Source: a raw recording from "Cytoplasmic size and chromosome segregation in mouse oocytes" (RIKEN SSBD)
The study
The authors make the cytoplasm of mouse oocytes smaller or larger, film controls alongside, and ask whether cytoplasmic size affects the spindle, which has no centrosomes, and chromosome segregation in meiosis I.

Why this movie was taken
It is one of a set of long live recordings for comparing cytoplasmic sizes. Whether this oocyte is halved, doubled or control was not recorded, nor was the stage at the first frame. Left: confocal fluorescence, maximum projection of 11 planes 4 µm apart; green (EGFP) is probably spindle microtubules and magenta (mCherry) probably chromosomes, both inferred. Right: transmitted light, middle plane only. There are 199 frames about 5.04 min apart, 0 to 998.4 min; 0.119 µm per pixel, 53 µm field, so parts of the cell can lie outside it. Whole-field jumps are probably the microscope re-centring on chromosomes. 31 frames are missing and black. Images are smoothed, gamma 0.8, with fixed contrast per channel, so a weak channel can be mostly background; bleaching is uncorrected. Projection hides depth. The recording was not chosen for its content and may be uneventful.

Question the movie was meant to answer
How do the chromosomes and spindle of this oocyte behave during the recording, and when do any changes occur?

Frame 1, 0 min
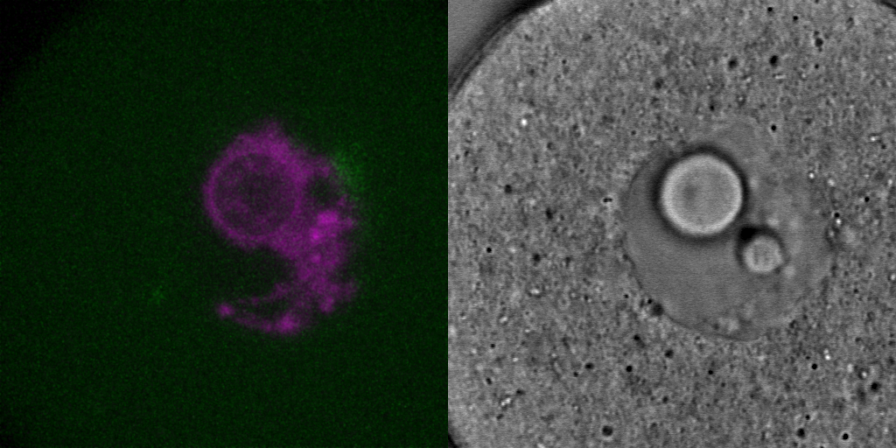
This mouse oocyte is still in prophase I arrest, with its nucleus, the germinal vesicle, intact. In transmitted light a smooth, clear nucleus about 24 µm across sits in granular cytoplasm, with a sharp border and two refractile nucleolus-like bodies. The probable chromosome marker forms a shell around the larger body and extends as clumps and strands through one side of the nucleus. Chromatin ringing the nucleolus is known from other work to mark nearly or fully grown oocytes that have largely silenced transcription and can resume meiosis. No spindle has formed. The probable microtubule marker is mostly diffuse, as expected for dispersed tubulin or short microtubules, with a faint patch beside the nucleus that is probably a microtubule-organizing centre.

Normally, CDK1 activation breaks down the nuclear envelope and the chromosomes condense into bivalents. Without centrosomes, acentriolar organizing centres and microtubules nucleated around chromosomes build a spindle that gradually becomes bipolar. The bivalents align, homologues separate, and one set leaves in a small polar body. The experiment asks whether cytoplasmic volume, which sets the supply and dilution of spindle and checkpoint factors, alters this process. Most of the cell's edge lies outside the field, so its size class cannot be judged here.

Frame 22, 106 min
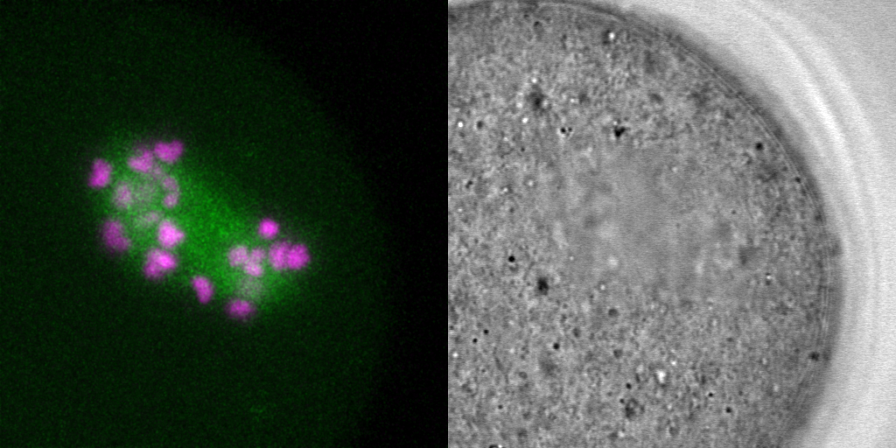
The oocyte has resumed meiosis: its nuclear envelope broke down between 20 and 25 min, and it is now in early prometaphase I, building a spindle. At 15-20 min the nuclear border was already fraying on one side while the large nucleolus persisted; by 25 min the nucleolus was gone, granular cytoplasm was invading the nuclear area and the chromatin had clumped, and by 35 min it was a compact knot of thick threads. Rising CDK1 activity, not imaged here, probably drove these steps.

By 50 min the chromosomes were brighter clumps with probable microtubules massed mainly on one flank, and by 106 min the microtubules form a much larger elongated body, about 27 µm long. The chromosomes are now separate, compact bodies, probably bivalents, lying mostly on its surface. Growth from both organizing centres and chromatin would fit.

The two chromosome groups toward its ends are unlikely to be anaphase so soon after breakdown. In other mouse oocytes, bivalents first move over the spindle surface toward a belt at the future equator [PMC12457643]; here they are carried toward both ends instead, or projection of a ring gives that appearance.

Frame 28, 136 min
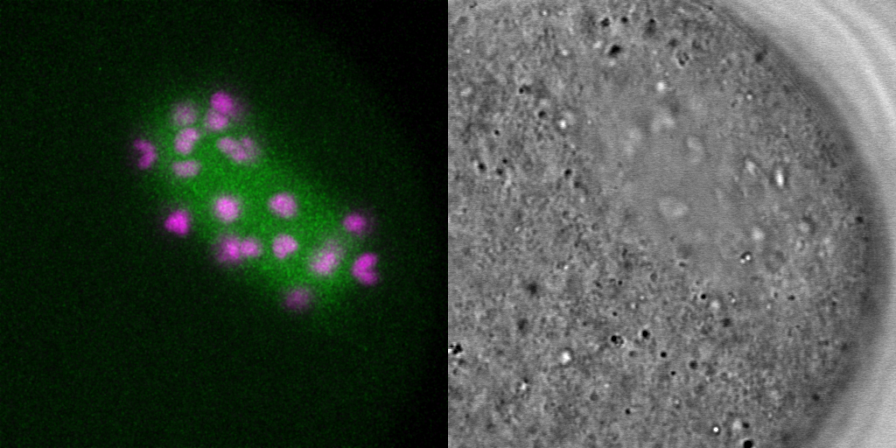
The oocyte is still in prometaphase I. Its bivalents are spreading along an elongating spindle, with no metaphase plate yet. At 116 min a nearly chromosome-free stretch of microtubules still separated the two groups. From 126 min individual bivalents lie progressively nearer the middle, and by 136 min about 17 or 18 distinguishable bodies, close to the mouse's 20 bivalents, are scattered from end to end. This supports the earlier reading that the two groups were not anaphase sets.

The probable microtubules now form a longer barrel with broad, unfocused ends, and the chromosome spread along its axis has grown from roughly 26 to 30 µm, though a change in tilt could contribute. Sliding of antiparallel microtubules by kinesin-5 probably drives elongation. In other mouse oocytes, bivalents travel along the spindle surface on lateral attachments and chromokinesins before stable kinetochore fibres form; similar transport would explain this gradual, uneven redistribution. Several bivalents remain at the ends, so congression is far from complete.

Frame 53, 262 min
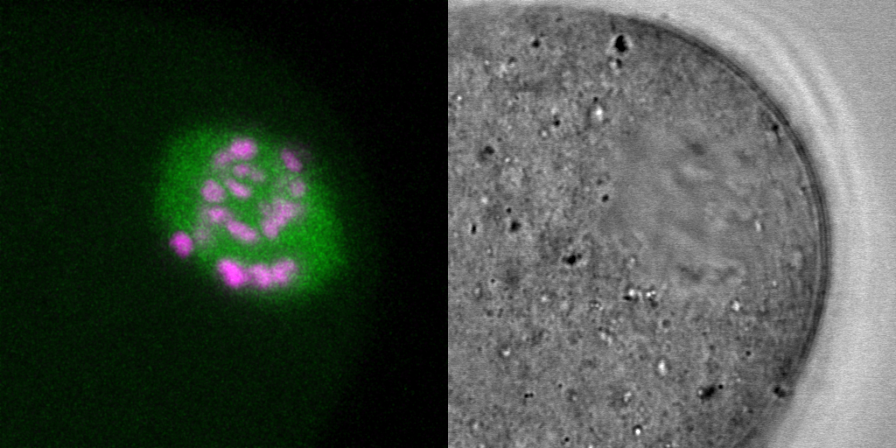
The oocyte is now in late prometaphase I. Its bivalents are congressing and its spindle is becoming a shorter, broader barrel, without a tight metaphase plate yet. Spindle length stays near 36-40 µm from 156 to 202 min, then falls to about 34 µm at 222 and 27 µm at 262 min.

Congression starts unevenly: by 176 min the pole farther from the nearby cortex is a chromosome-free cap, while bivalents remain at the opposite pole through 222 min. By 262 min both poles are clear and the bivalents occupy roughly the middle 13-15 µm. Tilt could shorten the projected spindle, but it would not clear the poles, so congression is real.

Over the same hour the spindle also drifts toward the cortex: the centre of the chromosome set goes from about 19-20 to 15 µm from the cell's edge in projection. In other mouse oocytes actin filaments carry the spindle to the cortex so that the division can be unequal [PMC3128265].

Several bivalents now look stretched along the spindle axis, suggesting that homologous kinetochores are being pulled toward opposite poles. One bivalent at the spindle edge still stands apart. Homologues have not separated.

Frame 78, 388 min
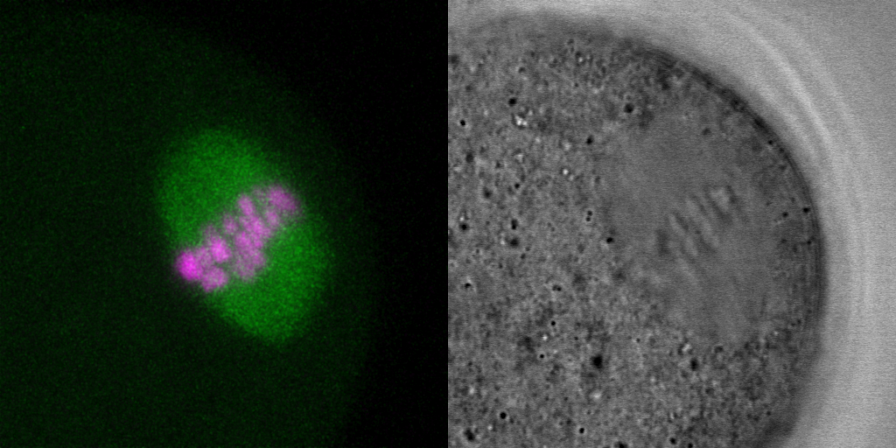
The oocyte has reached metaphase I about 6 h after envelope breakdown: its bivalents now form a plate across the middle of the spindle. Alignment is gradual. At 303 and 323 min the bivalents still occupy a broad, slanted band, several of them stretched along the spindle axis. The straggler seen at 262 min has rejoined the others by 303 min. The set is more compact at 348 min, and by 388 min the plate is about 6-7 µm thick and 16 µm wide, with broad chromosome-free half-spindles on both sides.

Spindle length stays near 28 µm, so alignment comes from bivalents moving within the spindle, although changing tilt may exaggerate the final narrowing. Stabilizing kinetochore fibres and opposing pulls on homologues probably hold them at the equator. The parallel rods in transmitted light fit bioriented bivalents.

The spindle also appears to have turned, its axis now lying more nearly along the nearby cortex than toward it. Homologues remain together, with no anaphase or polar body.

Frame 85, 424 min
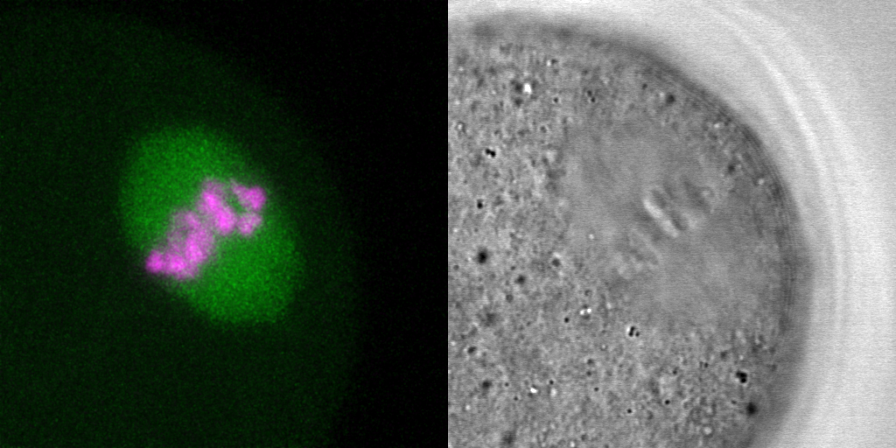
The oocyte is holding in metaphase I, about 6.5 h after envelope breakdown, with its bivalents kept near the spindle equator by forces that still jostle them. Between 398 and 419 min the bivalents line up in a neater row across the spindle, most of them stretched along its axis. By 424 min the row is slightly more uneven, but both half-spindles remain free of chromosomes. Spindle length stays near 26-28 µm, and the spindle still lies roughly along the nearby cortex.

This small back-and-forth probably reflects kinetochore fibres growing and shrinking while cohesin on the chromosome arms, beyond the crossovers, holds homologues together against the pull. Small changes in tilt could add to it. At the cortical end of the plate, two bodies with a gap between them, visible by 413 min, could be a stretched ring bivalent or two neighbours. The gap does not spread through the plate, so it is not anaphase. Whether checkpoint signalling is still delaying anaphase cannot be seen here.

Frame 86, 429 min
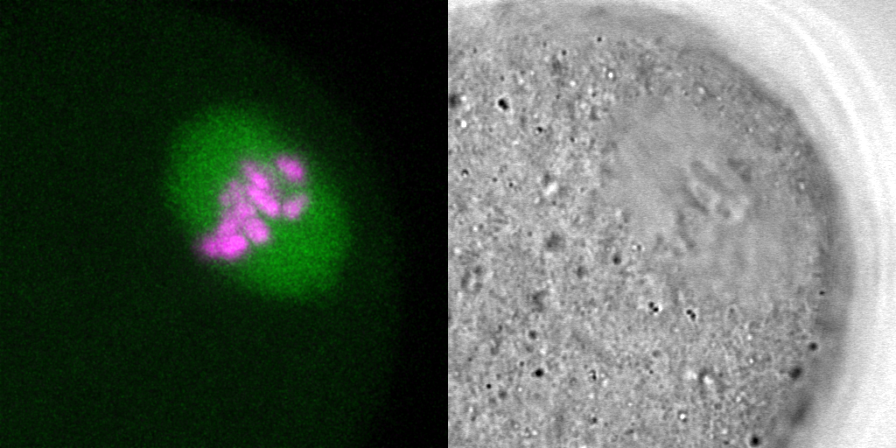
The oocyte is still in metaphase I, but its plate has loosened. At the plate's cortical end, the two bodies already noted have moved farther apart along the spindle, from about 3 to 5 µm between centres, and the gap between them is clearer. Most other bivalents stay together near the equator, including long ones still stretched pole to pole, and transmitted light still shows parallel rods. The spindle is still about 27 µm long, with chromosome-free half-spindles.

The widening pair could be homologues beginning to part, but two neighbouring bivalents oscillating independently, or turning to reveal a gap, would look similar. Anaphase I normally releases all bivalents within minutes, as APC/C activity frees separase to cleave arm cohesin. Here no gap runs through the whole plate, so anaphase onset is not established. Whether the other bivalents divide next will help distinguish these explanations.

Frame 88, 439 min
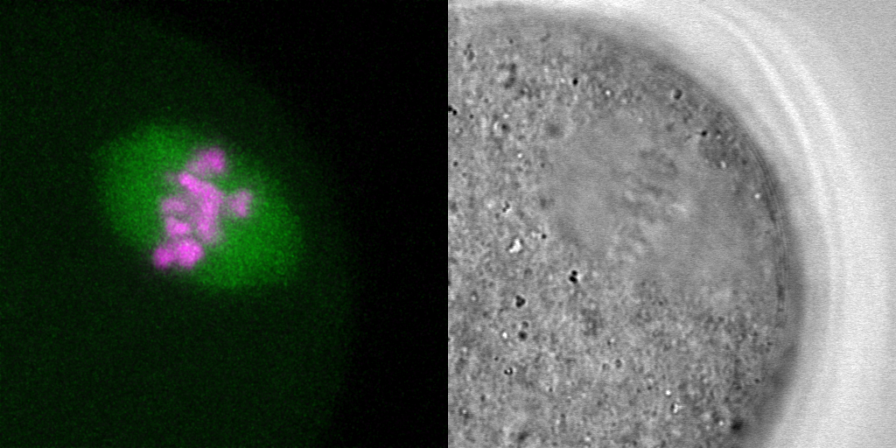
The oocyte's chromosomes are becoming less orderly at the equator, but anaphase I still cannot be called. The separated body at the plate's cortical end now lies farther toward one pole, about 6 µm from its former neighbour. Elsewhere, a partial gap has opened between a long curved chromosome mass and several smaller bodies on the other pole's side. The two sides still meet at places, and they do not form two clean, opposing sets. The spindle keeps its length of about 27 µm, with chromosome-free half-spindles, so the poles are not visibly moving apart.

The whole spindle has also turned: its axis swings by about 20 degrees between 424 and 439 min, so that one pole now points more toward the cortex. The plate is therefore being seen from a changed angle, which makes a rotated view a real competitor to uneven homologue separation. Strong oscillation of intact bivalents could also open such gaps. Ten minutes without a clean split argues against a synchronous anaphase having begun at 429 min, but onset just before this frame remains possible. Continued poleward movement of both sides would decide it.

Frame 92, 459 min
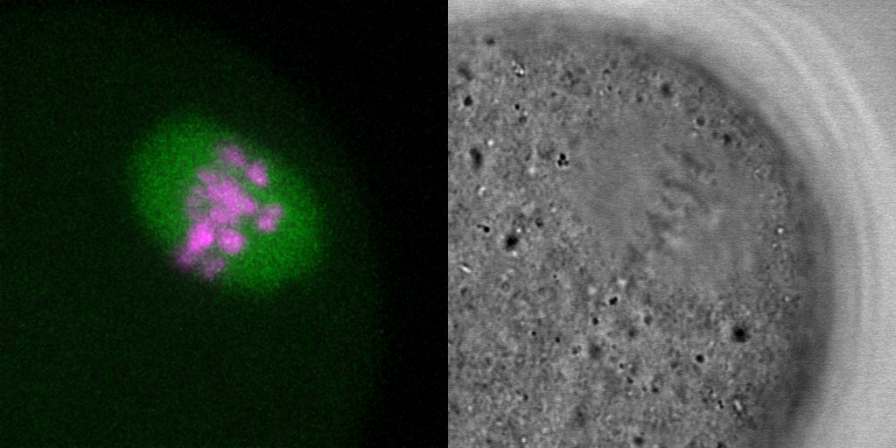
The oocyte is still in metaphase I, about 7 h after envelope breakdown, and its bivalents are oscillating around the equator rather than separating. The partial gap seen at 439 min does not develop into two sets: by 449 min the chromosomes again form one broad plate, and at 454 min most are drawn into a compact band. By 459 min the band is looser again, with several bodies displaced toward the same pole and no matching set moving toward the other.

This reversal over 20 min makes the anaphase onset considered at 439 min unlikely. The body lying apart on one side approaches the plate at 449-454 min and then stands off again, as a poorly balanced bivalent might, though tilt could contribute. Parallel rods persist in transmitted light, and the spindle remains about 26-28 µm long. Arm cohesin therefore probably still links most homologues while kinetochore fibres pull them unevenly; continued checkpoint inhibition of APC/C would fit, but is not imaged.

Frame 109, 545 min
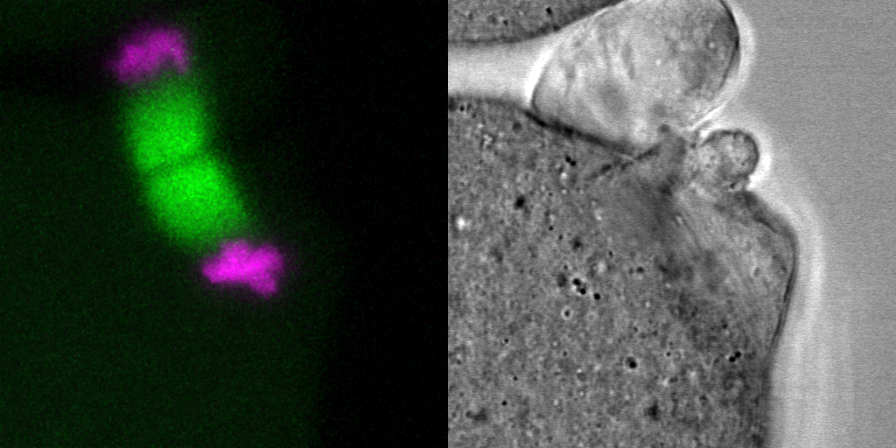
The oocyte has left metaphase I: homologues separated between 519 and 529 min, about 8.3 h after envelope breakdown, and by 545 min it is in telophase with a deep furrow. The plate tightened again by 479 min and was still single at 519 min, on a 26-28 µm spindle lying along the cortex. By 529 min two complete-looking sets lie about 15 µm apart on a spindle about 36 µm long; they are 23 µm apart at 534 and 28 µm at 545 min. APC/C activation and separase cleavage of arm cohesin probably released them, with kinetochore pulling and midzone sliding driving separation.

Because the spindle lies side-on, the cortex first bulges over both sets: at 534 min two translucent lobes flank a cleft that cuts in at the dark midline of the central spindle. In meiosis II of other mouse oocytes, such twin protrusions form before the spindle rotates and one collapses [PMC8448345]. By 545 min one lobe has grown to about 24 µm, probably the forming polar body, while the other is flattening over the retained set.

No lagging chromosome is obvious, though equal segregation cannot be counted. The granular cytoplasm beyond the lobe is a neighbouring oocyte, present well before division.

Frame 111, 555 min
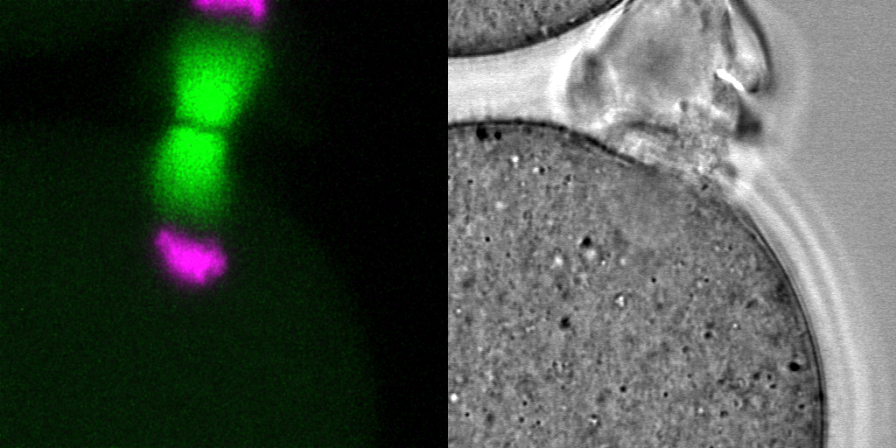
The oocyte is turning its dividing spindle to point outward while the furrow squeezes the central spindle. Between 545 and 555 min the spindle axis swings by about 35 degrees, from lying along the surface to crossing it, and the bulge over the retained set disappears into a smooth, rounded cortex. In meiosis II of other mouse oocytes, rotation likewise goes with collapse of the protrusion over the set that is kept [PMC8448345]; the same imbalance between furrow ingression and cortical attraction of chromosomes may act here, though these forces are not imaged. The turn places the furrow at the base of the single remaining lobe.

At the dark midline, the microtubule bundle narrows from about 8 µm at 545 min to 6 by 555 min, and it is brightest just on either side. An actomyosin ring probably gathers the antiparallel microtubules into a tighter bundle, an early step toward a midbody. The chromosome sets are about 30 µm apart, up from 28, so separation has slowed. By 555 min the outer set is partly out of view.

The translucent lobe becomes folded, as in a polar body being pinched off. Microtubules still span the constriction, so abscission is not shown.

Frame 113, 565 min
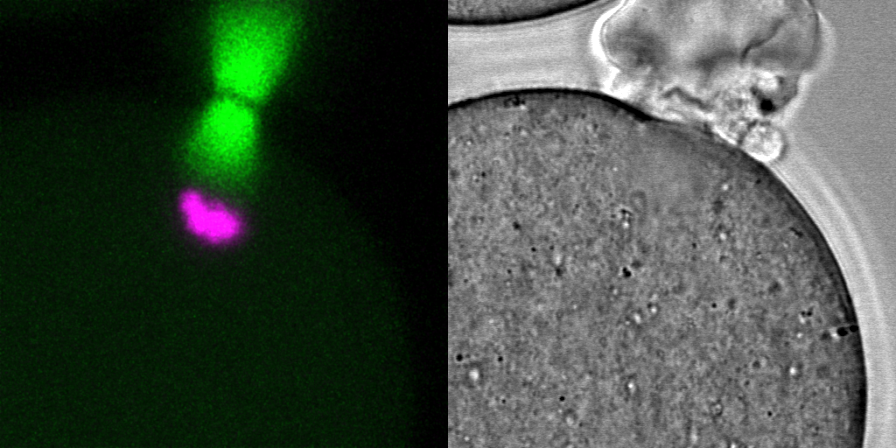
The oocyte is still constricting the bridge to its probable polar body. The microtubule bundle narrows at its dark midline from about 6 to 5 µm, a little more slowly than before, and the oocyte-side half changes from a barrel to a cone that flares toward the retained chromosomes. Continued actomyosin tightening around the central spindle would produce this shape. Dense microtubules still flank the midline, so the bridge is intact and no thin midbody has formed.

The retained set becomes slightly smoother and more compact, and its distance from the midline falls from about 16 to 15 µm. That suggests spindle elongation has ended on this side, although tilt could account for so small a change. The outer set is out of view by 565 min.

The polar lobe keeps changing its folds. A round body about 4 µm across, clear beside its base at 560 and 565 min, is probably a cortical bleb or shed fragment, while the oocyte cortex stays smooth.

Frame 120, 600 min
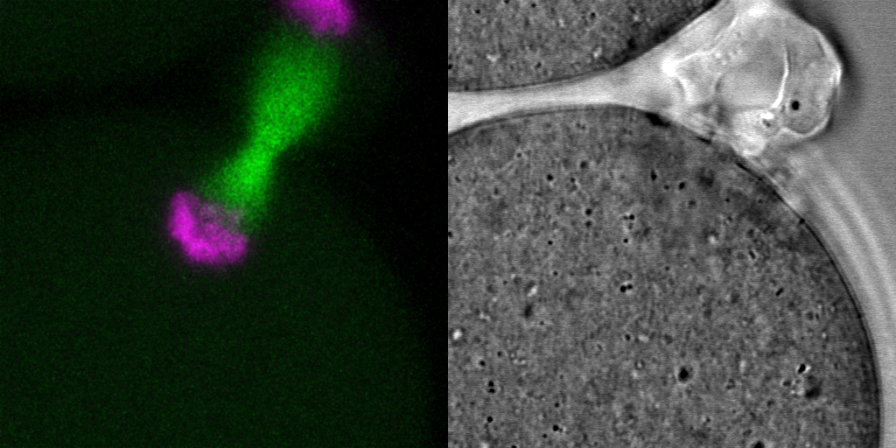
The oocyte is completing polar body formation: its bridge has narrowed further, the central spindle is thinning out, and the retained chromosomes are spreading. The microtubule waist falls from about 5 to 3.5 µm by 585 min, then changes little. Between 590 and 600 min the microtubule signal weakens on both sides and the dark midline fades, too quickly for bleaching to be the likely cause. Microtubules are probably depolymerizing as the overlap matures toward a midbody, but they still span the waist.

The retained set broadens from a compact bar about 9 by 5 µm to a dimmer cup about 11 by 7 µm, hollow toward the spindle. Individual chromosomes may be loosening into a ring, or chromatin may be partly decondensing as CDK1 activity dips. Mouse oocytes normally enter meiosis II without rebuilding a nucleus, so whether this persists matters.

The outer set, visible again, lies within the folded lobe, supporting its identity as the polar body. The sets are still about 30 µm apart, so separation has essentially stopped.

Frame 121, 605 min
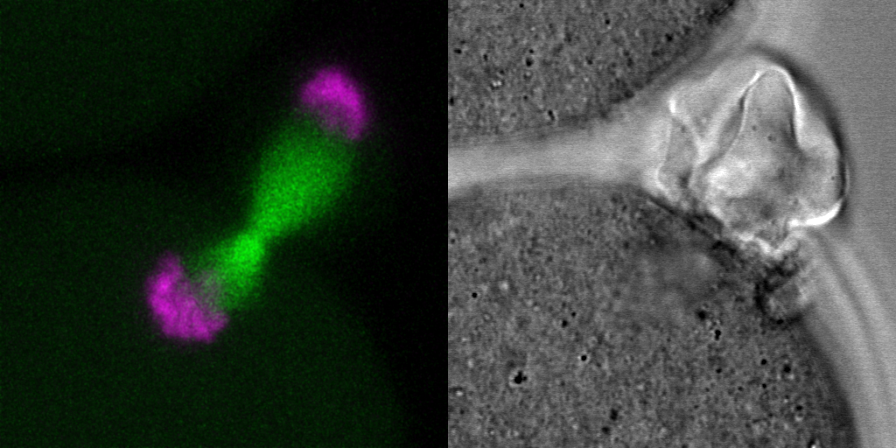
The oocyte is still joined to its polar body by a narrow microtubule bridge, and little has advanced in these 5 min. The waist is about 3-4 µm wide, within measuring error of the last frame, and microtubules still cross it, so abscission is not shown. The bridge is lopsided: on the oocyte side a short, denser stub runs about 12 µm from waist to chromosomes, while on the polar body side the microtubules fan out, dimmer and broader, over about 18 µm. The sets remain about 30 µm apart.

The outer set, now fully visible, forms the same kind of cup as the retained one, hollow toward the spindle. This shared shape suggests that both sets are responding to a common cue, probably chromosomes loosening around the outside of each spindle end as CDK1 activity dips, rather than something peculiar to the oocyte side. Neither set shows a clear nucleus. The waist lies at the base of the folded lobe, where the cortex should be pinching; the lobe's altered folds may partly reflect a new focal plane.

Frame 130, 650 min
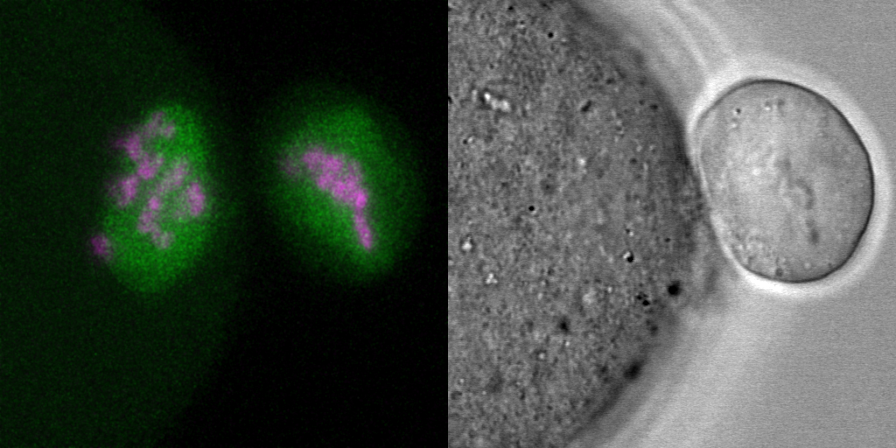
The oocyte has cut the microtubule link to its polar body and gone straight into meiosis II, rebuilding a spindle without forming a nucleus. The waist thins to about 1.5 µm by 620 min and to a fine thread at 625; a faint strand still crosses at 630-635 and is no longer distinguishable by 640. The tapering stub on the oocyte side is gone by 645. Membrane abscission cannot be resolved.

By 620-625 min the retained cup has broken into separate compact bodies, so the earlier spreading was loosening, not decondensation. Low but rising CDK1 activity probably kept them condensed. The new spindle is already gathering around them while the last strand persists, and it becomes an oval about 22 by 13 µm, whose long axis swings from pointing at the cortex at 635 min to lying along it at 650. Chromosomes are scattered over it, one at its edge, as in prometaphase II.

The polar body smooths from folded to round, about 21 by 24 µm and much smaller than the oocyte, so the division was asymmetric. Its chromosomes form a band with microtubules on both sides, suggesting that it too retains M-phase activity.

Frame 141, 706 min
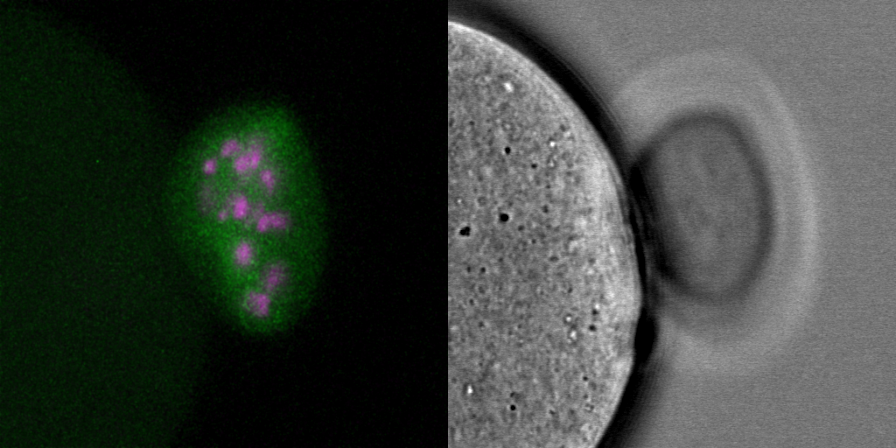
The oocyte's meiosis II spindle is becoming more orderly, while the polar body's chromosomes are losing alignment. From 650 to 686 min the oocyte spindle's outline shrinks from about 22 by 13 µm to a 13-14 µm circle. The outlying chromosome rejoins the set by 661 min, and by 686 min compact bodies are spaced across a rosette. This fits a spindle turning toward end-on view, with its chromosomes seen face-on, but a rounder spindle would look similar, so metaphase II is likely rather than established.

By 706 min the oocyte's set is missing, probably because the imaged planes shifted away from it; this is not evidence of spindle disassembly.

The polar body's chromosomes gradually disperse from a band about 14 µm long into separate bodies spread over 21 µm, amid more diffuse microtubule signal. They stay compact without a visible nucleus, consistent with lingering M-phase activity. Weakening kinetochore attachments or spindle decay could explain the scatter, although rotation could add to it.

